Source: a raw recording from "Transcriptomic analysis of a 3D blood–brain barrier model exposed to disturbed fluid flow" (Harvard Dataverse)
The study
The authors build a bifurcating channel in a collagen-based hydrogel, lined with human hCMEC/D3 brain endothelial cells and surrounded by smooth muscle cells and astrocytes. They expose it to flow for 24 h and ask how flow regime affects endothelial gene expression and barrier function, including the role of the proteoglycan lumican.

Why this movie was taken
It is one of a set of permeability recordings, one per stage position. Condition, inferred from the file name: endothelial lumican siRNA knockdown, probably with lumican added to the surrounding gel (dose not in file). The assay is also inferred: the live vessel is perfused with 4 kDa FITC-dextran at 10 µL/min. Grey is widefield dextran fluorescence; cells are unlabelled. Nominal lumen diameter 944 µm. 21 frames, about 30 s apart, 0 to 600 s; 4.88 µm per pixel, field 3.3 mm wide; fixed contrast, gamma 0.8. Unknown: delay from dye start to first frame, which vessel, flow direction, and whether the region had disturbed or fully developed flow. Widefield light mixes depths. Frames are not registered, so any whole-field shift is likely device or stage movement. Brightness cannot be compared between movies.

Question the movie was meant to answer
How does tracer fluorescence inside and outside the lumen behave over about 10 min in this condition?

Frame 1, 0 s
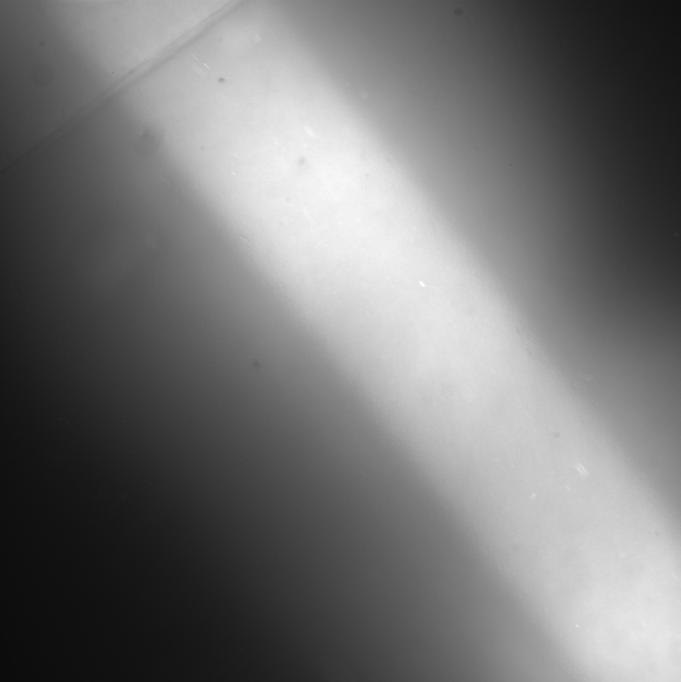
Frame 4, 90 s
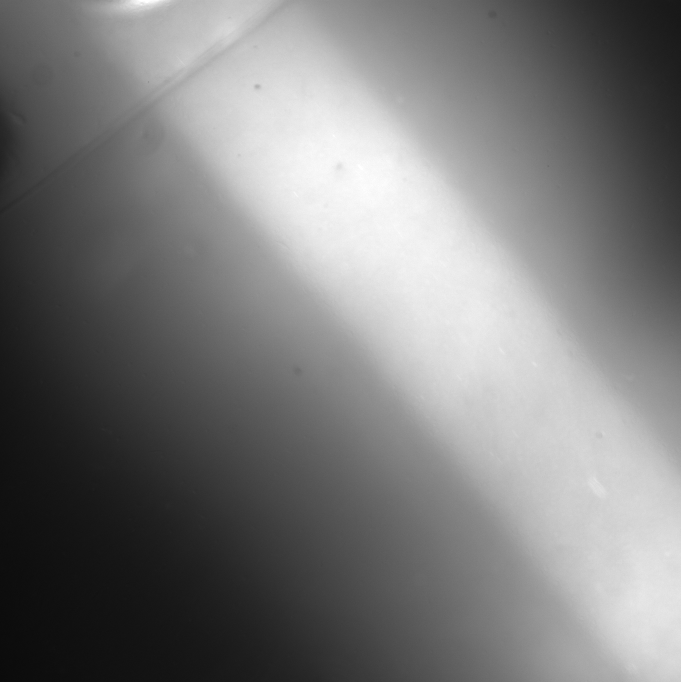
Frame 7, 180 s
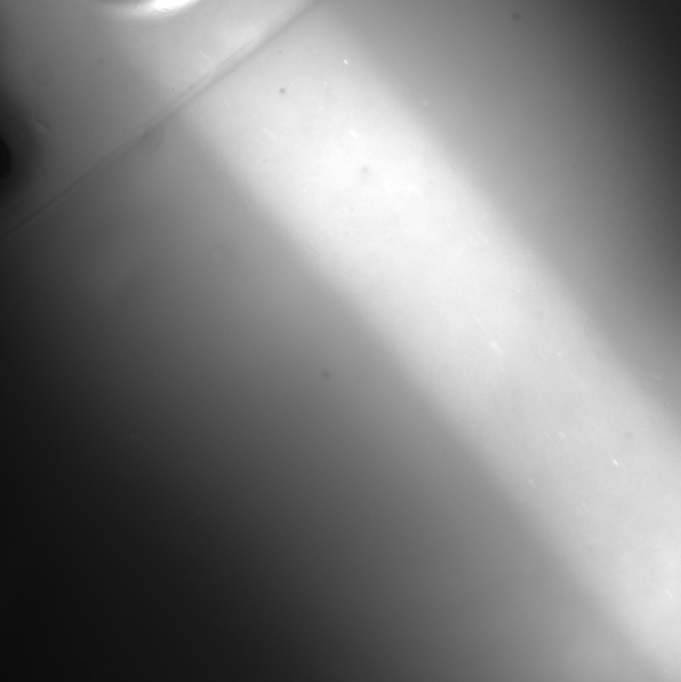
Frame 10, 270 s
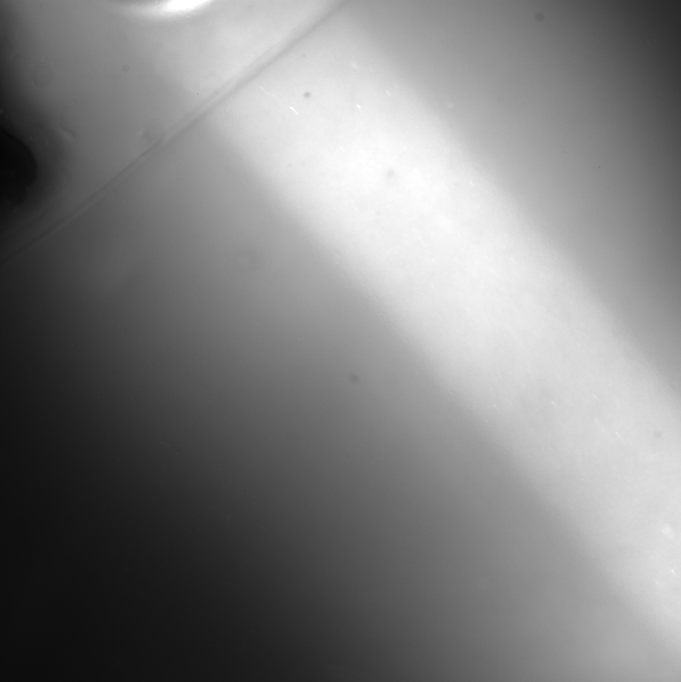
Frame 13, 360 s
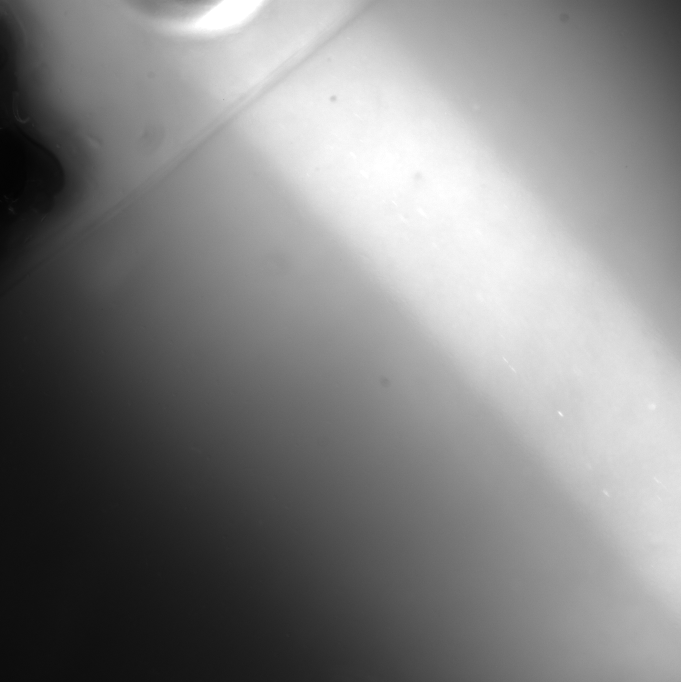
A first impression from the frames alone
The dextran profile in the gel flattens as it rises, unlike simple leakage from the wall. Seen: by the values in the notes, gel 100 µm out rises from about 63% to 78% of the lumen level, and gel 400 µm out from about 40% to 62%. The near-to-far difference therefore shrinks from about 23 to 16 points while the lumen stays nearly flat. Known: dextran entering only through the wall and spreading by diffusion should raise near gel first and keep or steepen the gradient over 10 min. Inference: something besides in-plane diffusion may fill the gel, such as pressure-driven flow through the collagen, dextran leaked before recording and now spreading, tracer above or below the vessel, or dye pooling over the gel. Drift through uneven illumination could produce part of it. Position 1, which hardly moved, reportedly shows a similar gain, but whether its profile also flattens is not stated.

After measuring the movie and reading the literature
Dye profile flattens, but ordinary leakage can flatten
The dye glow beside this engineered brain vessel does get flatter as it rises, but this device slid nearly a millimetre while being filmed, and in the one position that stayed still a milder version matches ordinary outward spreading of dye that started leaking before filming.

The vessel carries a small fluorescent dextran; the question is how it reaches the collagen. The reader saw the gel brighten on both sides while the near-to-far difference shrank, and argued that leakage through the wall should not do this.

What could not be tested comes first. The illumination could not be corrected from this movie, and dye start time, tracer depth and pressure are unknown. The cause here is inferred.

The observation is real in the pixels. The device moved as a rigid body, about 0.96 mm sideways with a 5.8 degree turn. After following it, the difference between gel 100 and 400 um from the wall falls from 0.200 to 0.133 of lumen brightness on the left and 0.219 to 0.158 on the right, in 5 of 5 segments. Elsewhere it appears on 3 of 6 vessel sides: mildly on both in still position 1, on one in movie 001, on neither in position 2. Drift, uneven light and the summing of depths by widefield imaging could have produced part of it.

The inference fails on a general point. Once gel beside the wall nears its plateau, distant gel catches up. A no-flow cylindrical diffusion model with an open wall and ten minutes of preloading fits position 1 in size and timing, flattens by about 8%, and predicts a 10% apparent lumen rise where 9% was measured. In position 1, on 2 of 2 sides, gel at 40 um has made 37-38% of its gain by 150 s and gel at 800 um 21-22%, the order expected of outward spreading. Removing the lumen's own rise leaves this fall.

Several measurements go against a tidy account. The timing test is clear in 1 of 3 movies: weak in 001, where removing the lumen rise abolishes the near-wall trend, and uninformative in position 2. Slow wall flow fits position 1 slightly better, so flow is not excluded. Models held to the paper's reported permeability range fit worse. The flattening in this movie is stronger than any no-flow model gave, and drift toward the edge does not obviously explain its right side.

The paper reports one permeability per region from one outside-lumen slope; I found no profile. The nearest opened work, PMC6764995, takes profiles with a pre-dye baseline. What remains is modest: a slope taken after an unknown delay depends on distance and time as well as on the barrier. A pre-dye baseline, a flat-field image, confocal stacks and two lumen pressures would settle it.

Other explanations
(a) Pressure-driven flow through the wall and gel in addition to diffusion: about 20%. For: 0.05-0.1 um/s wall filtration gives the best joint pos1 fit (gain rms 0.007-0.010 against 0.013-0.015 without flow, same timing), and flow models can flatten more (ratio down to 0.74). Against: one extra parameter for a small gain on intensities not corrected for illumination; not required; no pressure data. Timing-only fits overpredicted the gain both with flow and without, so that did not separate them.
(b) Drift through uneven light as the whole cause: about 10%. For: left/right asymmetry, weaker effect in still pos1. Against: mild flattening in pos1 without drift; the right side flattens while moving toward the edge.
(c) Pooled dye over or under the gel, or growing glare, as main cause: about 5%. For: left gel at 1 mm gains 53 of about 230 levels; the 9% lumen rise in pos1 shows common-mode light. Against: a rise-together model fits pos1 timing worse (0.048 against 0.015).
(d) Bleaching or saturation: unlikely; lumen steady to 1-2%, saturated pixels about 0.5% at most. Focus was not measured separately.

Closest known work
Nearest opened: PMC6764995 (passages): iPSC brain microvessels, intensity profiles before and up to 60 min after dye, P=(d/4)(1/dI)(dI/dt)0. Same kind of measurement, but with a pre-dye baseline; flattening not discussed in the passages read.
PMC9700938 (passages): same assay and data; one slope, no profile.
PMC11941619 (passages): hCMEC collagen channel; uses the INITIAL slope, avoiding the late regime.
PMC5429672 (passages): gel device; notes a pressure difference can be set between channels; no profile flattening in the passages read.
PMC6172138: search abstract only, not opened.
Left as new: only this dataset's case. Late catch-up of distant gel is textbook diffusion (established knowledge; modelled); no paper found describes it for this assay.

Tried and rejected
Automatic wall finding failed; guided lines replaced it, hand-placed lines in the other movies. Self-calibrated flat-fields failed: gel brighter than lumen on the right, light centre 1,392 px above the frame. Absolute fold profiles of pos1 fit poorly (rms about 0.07, calls rise too much far out). Timing-only fits were dropped as decisive because the best ones overpredicted gain, 0.25-0.42 against 0.15-0.17; a joint fit replaced them. Model fits to lumen-subtracted data in a check are not used, because the model was not subtracted in the same way. Black-level changes of 0-6 levels left the pos1 trend unchanged. This movie's own timing test is uninformative under drift.

